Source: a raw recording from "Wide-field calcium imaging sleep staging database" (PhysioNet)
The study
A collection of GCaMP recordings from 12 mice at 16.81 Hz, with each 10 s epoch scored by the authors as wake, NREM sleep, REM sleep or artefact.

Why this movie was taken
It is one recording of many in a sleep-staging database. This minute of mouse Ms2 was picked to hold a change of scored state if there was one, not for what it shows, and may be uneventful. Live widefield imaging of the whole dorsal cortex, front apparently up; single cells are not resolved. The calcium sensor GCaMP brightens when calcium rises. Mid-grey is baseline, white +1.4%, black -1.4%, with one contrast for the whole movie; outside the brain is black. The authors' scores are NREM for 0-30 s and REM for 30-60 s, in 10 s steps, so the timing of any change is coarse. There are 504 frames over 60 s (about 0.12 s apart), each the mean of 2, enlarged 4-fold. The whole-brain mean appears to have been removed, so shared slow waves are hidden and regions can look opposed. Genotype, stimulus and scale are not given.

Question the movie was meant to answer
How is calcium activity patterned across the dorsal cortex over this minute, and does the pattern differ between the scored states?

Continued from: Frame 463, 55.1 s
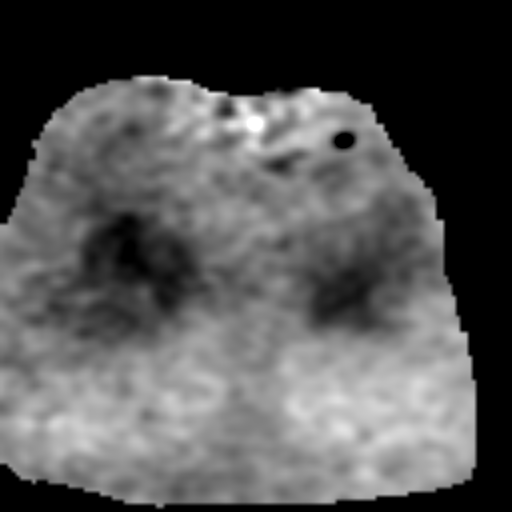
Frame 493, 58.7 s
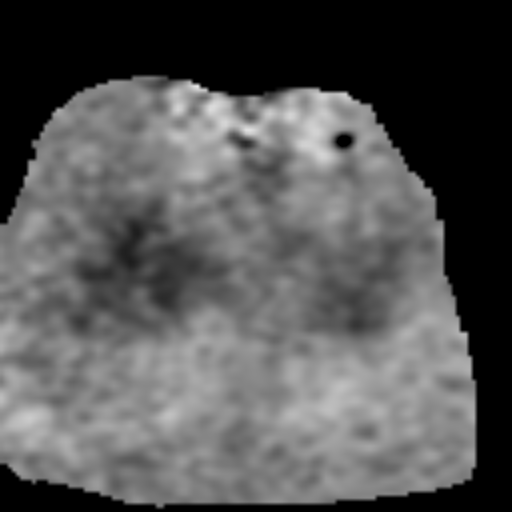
Visual cortex surges once more in scored REM, almost only behind the favoured hemisphere, and then the whole pattern weakens abruptly. From 55.6 s visual neurons there climb from about 0.7% to over 1.0% by 55.9-56.1 s, while visual cortex of the partner gains little. The favoured somatomotor focus is relatively shallow when the rise starts, at about -0.6%, and falls back to about -1.0% by 56.3 s, so its fall cannot explain the onset. Anterior frontal cortex loses its excess near 55.7 s, so mean removal may still contribute. The decline I read at 55.1 s was therefore a dip on this side only.

At about 57.0-57.2 s, within roughly a quarter of a second, the favoured focus recovers from about -0.9% to -0.4%, the partner from about -0.9% to -0.65%, and the visual excess shrinks from 0.75% to 0.5%. Differences then change little to 58.7 s, leaving shallow central lows, deeper and broader in the partner. This paired recovery reverses the paired fall at 47.7-48.0 s and is too fast for blood volume. It suggests a network state of about nine seconds that starts and ends with a shared change in input, perhaps thalamic, while the depth on each side varies within it.

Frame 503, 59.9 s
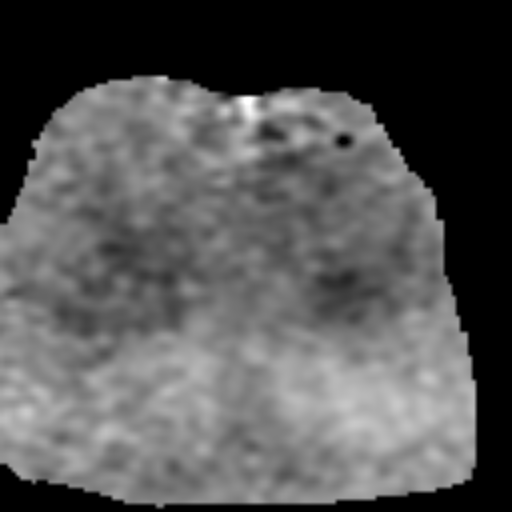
The activity differences between cortical areas keep shrinking in the last second of scored REM. Somatomotor cortex ripples on both sides, slightly deeper at 59.0 s and shallower at 59.5 s, and stays at about -0.5% to -0.8% before ending near -0.5%, far from the -1.0% or lower of the preceding stretch. Visual cortex rises briefly at 59.5-59.6 s to about 0.6% behind the favoured focus and falls back to below 0.5% by 59.9 s. That is about half the height of the surges at 53.3 and 56 s, and within the ordinary flicker of this area, so the waning I inferred at 58.7 s continues. Lateral frontal cortex of the favoured hemisphere dips slightly over the same interval, so mean removal may contribute to the ripple.

Over the minute, somatomotor lows span both scores, but they are deepest in one stretch of about nine seconds in scored REM, which begins and ends within a fraction of a second. The strong visual excess belongs to the same stretch. The paired steps suggest a shared change of input to both hemispheres, perhaps thalamic. One transition cannot show that REM itself causes it, and the first ten seconds of scored REM lacked it.

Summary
The dorsal cortex works here as coupled areas whose activity repeatedly diverges. GCaMP reports summed calcium entry relative to the hidden brain-wide mean, so a low may mean reduced firing or stronger firing elsewhere. In scored NREM (0-30 s), somatomotor cortex was below average almost continuously, by about 0.4%, and deepened in both hemispheres at about 21-24 s. Frontal and visual cortex took turns as the more active partner. Many of the quickest flickers lasted one moment of 0.12 s, faster than GCaMP usually clears, and are not reliable signs of pauses.

Nothing switched abruptly at 30 s. Somatomotor lows continued, and the favoured side neared average at about 35-39 s while medial frontal cortex became more active. The frontal lobe of the partner hemisphere lost its excess at about 33.5-35 s. Both somatomotor areas then slid down, most clearly by 42 s, and fell together within a quarter of a second at 47.7-48.0 s. For about nine seconds they stayed mostly near -1%, while visual cortex rose to 1.25% at 53.3 s. Medial frontal cortex lost its excess at about 50.5-51 s. At about 57 s both hemispheres recovered as quickly as they had fallen. Changing thalamic or cholinergic drive may explain this, but the movie does not measure it.

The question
The movie answers partly. Activity is patterned mainly as low somatomotor cortex on both sides against more active frontal or visual cortex. The visual-minus-somatomotor difference averaged about 0.5% in scored NREM, was no larger in the first ten seconds of REM, and reached about 1.8% at 50-55 s. In two other NREM-to-REM recordings of this mouse, the same difference also grew during REM, and in other mouse recordings motor cortex is suppressed and occipital cortex more active in REM (PMC9653484). The link with REM is therefore credible as a tendency. It is not exclusive: a similar map occurred in scored NREM in another recording of this mouse, and in one other mouse the difference shrank during REM. The medial frontal rise and the frontal loss in the partner hemisphere did not recur clearly in this mouse's other transitions. Mean removal, blood volume and 10 s scoring still limit the claim.

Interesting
1. Somatomotor cortex enters and leaves its deepest low by fast steps in both hemispheres (47.7-48.0 and 57.0-57.2 s), with visual cortex changing the opposite way. This suggests a REM substate lasting about nine seconds with a shared, perhaps thalamic, trigger. Confidence is high in the steps, low in the cause. Unsubtracted GCaMP with thalamic recordings would test it.

2. Relative activity passes from medial frontal to visual cortex within REM (50.5-51.1 s). The visual rise may reflect phasic REM, in which occipital activity follows pontine waves in other mice (PMC9653484). Confidence is moderate for the visual change, lower for the frontal one near vessels. Haemodynamic correction and eye and whisker tracking over many REM bouts would test it.

3. The hemispheres fall together but often recover separately (24.6, 35.3, 48.3 s), and recovery ran back to front at 35-37.5 s, against the front-first order of NREM. Shared input may start the lows while local circuits end them. Confidence is low to moderate. Silencing callosal or thalamic input while measuring recovery lags would test it.

